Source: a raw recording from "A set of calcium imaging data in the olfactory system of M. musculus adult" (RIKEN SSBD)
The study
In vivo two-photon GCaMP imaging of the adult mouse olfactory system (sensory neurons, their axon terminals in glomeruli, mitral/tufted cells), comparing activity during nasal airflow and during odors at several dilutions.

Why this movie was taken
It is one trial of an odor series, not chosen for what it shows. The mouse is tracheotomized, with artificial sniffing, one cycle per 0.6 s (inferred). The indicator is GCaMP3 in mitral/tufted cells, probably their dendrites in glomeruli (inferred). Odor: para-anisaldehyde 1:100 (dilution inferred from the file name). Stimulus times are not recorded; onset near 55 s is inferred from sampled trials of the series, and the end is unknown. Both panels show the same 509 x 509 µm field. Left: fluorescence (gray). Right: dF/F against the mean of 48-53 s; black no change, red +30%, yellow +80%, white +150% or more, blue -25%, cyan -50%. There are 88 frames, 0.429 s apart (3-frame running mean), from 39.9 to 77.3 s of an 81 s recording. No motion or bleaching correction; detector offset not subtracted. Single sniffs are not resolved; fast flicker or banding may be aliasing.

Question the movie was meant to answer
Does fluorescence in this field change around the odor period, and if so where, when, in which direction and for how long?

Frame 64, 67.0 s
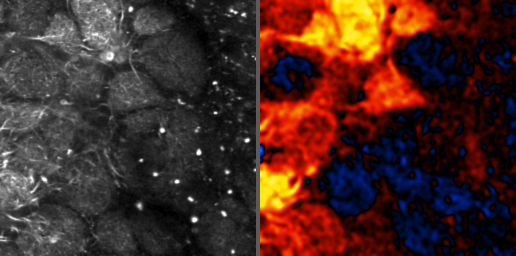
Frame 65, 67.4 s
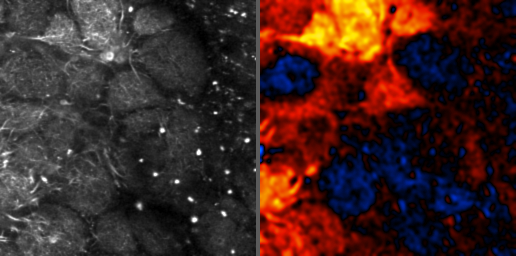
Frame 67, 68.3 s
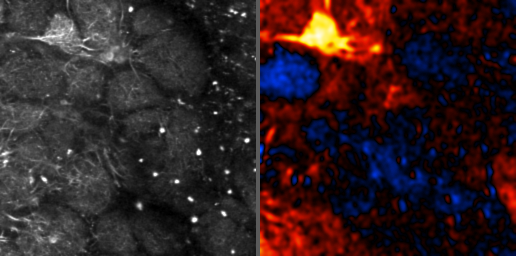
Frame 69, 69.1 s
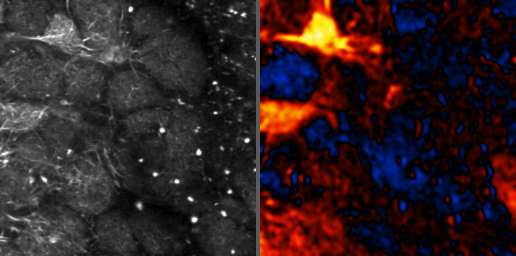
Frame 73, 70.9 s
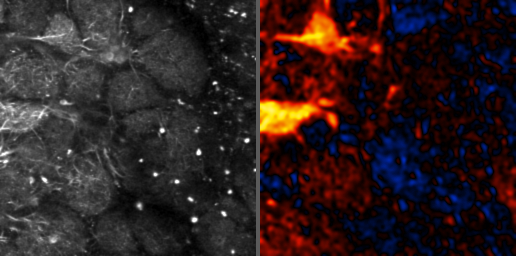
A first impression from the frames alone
A glomerulus is strongly suppressed mainly at odor end, for about 2-3 s, between two neighbours with added excitation. Seen: after a brief +33% rise this unit stays near reference through the odor, with only a patchily low core. At 67.4 s it becomes low across most of its area and reaches about -13% at 68.3 s, deeper than any odor-period suppression in the field. It recovers by about 70.4 s and then overshoots to about +12%. Its low begins as the collapse begins, before the glomerulus below rises, and ends while that one is still climbing. Inference: inhibition triggered by the odor-off change, loss of sensory drive that had been balancing inhibition during the odor, or partly the removal of stray light that had masked a constant low. The deepening while one neighbour brightens argues against stray light alone.

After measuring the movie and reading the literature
Smell ends, and one glomerulus briefly dips further
In one mouse, a processing unit of the smell centre that was already mildly quietened late in an odor became about twice as quiet for one to two seconds when the odor apparently stopped, then recovered to or above its starting level, in all three recordings of the same field.

What cannot be tested here comes first: no stimulus record, blank, other duration or sensory-axon recording is available, so the cause of the dip is inferred, and 'odor end' means the moment when most glomeruli collapse.

At that moment one large left glomerulus, near its starting brightness since shortly after odor onset, falls to -19% at 68.25 s, recovers by 70 s and rises to about +19%. Two further trials in the same field show troughs of -18% and -13.5% at the same frame. That is 3 of 3 trials in one mouse. The dip fills the outline of the glomerulus and is 5.6 to 14 SD below pre-odor fluctuation. It lasts longer than the three-frame running mean, which could blur its start by a frame but not create it. Motion is below 0.7 px, and the round glomerulus below moves the opposite way.

The raw mean includes light from out-of-focus neighbours, which could hide a constant low. The contrast of fine texture is insensitive to that veil, as a simulation confirms. By this measure the glomerulus is already about 11% down in the last two seconds of odor and 23-25% down at the dip, in each trial. Digital realignment and the choice of reference do not produce the change.

Several measurements limit the claim. In file 7 an earlier odor window is as low as the dip, and the extra fall relative to the whole odor period touches zero. With a wider filter the odor-period low in file 9 is within error. The texture rebound is weak in file 9. It is not the deepest suppression in the field: the round glomerulus is at -22 to -31% during the odor. Nor is it unique: a bottom-middle unit excited by the odor undershoots clearly in texture in 2 of 3 trials, and the right region falls further too.

The simplest reading is that inhibition, nearly balanced by sensory excitation, outlasts it by one to two seconds. Unmasking of a constant low contributes but probably does not suffice. Inhibition from the upper neighbour is possible, though its largest surge goes with the smallest dip. A change in the sensory axons is untested.

The likely source could not be read, and its Figure S4 may plot these trials. The nearest opened paper, PMC3578271, reports inhibited cells that rebound and OFF-excited cells. What remains is a brief deepening before recovery in one glomerulus: a reproducible case of a familiar kind.

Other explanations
1. Constant suppression unmasked as stray light disappears. For: a texture low exists during odor, and in file 7 is at times as deep as the dip. Against: texture falls 12-14 points from the last odor frames in each trial; estimated veil, texture minus mean, is about 12-16% of F0 in odor and still 8-10% at the dip, so its loss explains only part of the raw fall; a constant low needs 0.76-1.3 of the surround signal, and at 0.5 corrected values are already implausible. As whole cause 0.15; as contributor 0.9. 
2. Offset-triggered lateral inhibition from the upper or another OFF-excited unit. For: upper surge peaks at 68.25-68.7 s, at or just after the trough. Against: largest surge (+176%, file 7) goes with the smallest dip; the lower neighbour rises as the target recovers. Three trials are too few for a correlation. 0.2. 
3. Change in sensory neuron output at odor end (receptor inhibition outlasting activation, adapted airflow-driven firing). Glomerulus-specific, so compatible; untested. 0.2. 
4. Motion, focus, bleaching or valve artefact. For: slow puncta decline. Against: shifts below 0.7 px, negligible interpolation loss, opposite direction in the round glomerulus at the same instant, three repeats. Below 0.03.

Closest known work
PMC3578271 (opened, passages), the nearest: odor-OFF and odor-inhibited juxtaglomerular cells in mouse; inhibited cells resume quickly at odor end and 4 of 7 rebound. Same: inhibition, rebound and OFF excitation in the glomerular layer. Left as new: in one mitral/tufted glomerulus (cell type inferred) the low deepens at offset before recovering. 
PMC8059884 (opened, passages): suppressive and biphasic responses in mitral/tufted cells; suppressed calcium nearly always matched by suppressed glutamate. Suppression scored from onset to 0.5 s after offset; no offset-deepened dip in passages read. 
PMC4219419 (opened, passages): mitral cells occasionally show off-responses; none in almost 1000 external tufted cell-odor pairs. 
PMC3610170 (opened, passages): mitral/tufted glomeruli; offset responses tied to sniff bursts, whereas here sniffing is artificial (inferred). 
PMC11908152 (opened, passages): suppression grows with population excitation; concentration, not offset. 
PMC8127944 (opened, passages): includes 1 s after the plume because inhibition can give rebound excitation in tufted cells. 
PMC7335155 (opened, passages): inhibitory responses in sensory neuron glomeruli and somata; keeps rival 3 possible.

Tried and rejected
Ring subtraction: result depends on weight, so texture gain was used. Dark-gap stray-light estimate: pixels lie far from the target. Frame repeats, motion, puncta: no cause found. Neighbour surge scaling: reversed in file 7. Interpolation loss and choice of reference as causes of the texture fall: rejected. Unregistered texture gives the same direction, with dips -29 / -31 / -24. 'The only glomerulus that does this' was dropped. The first script failed and was rerun.

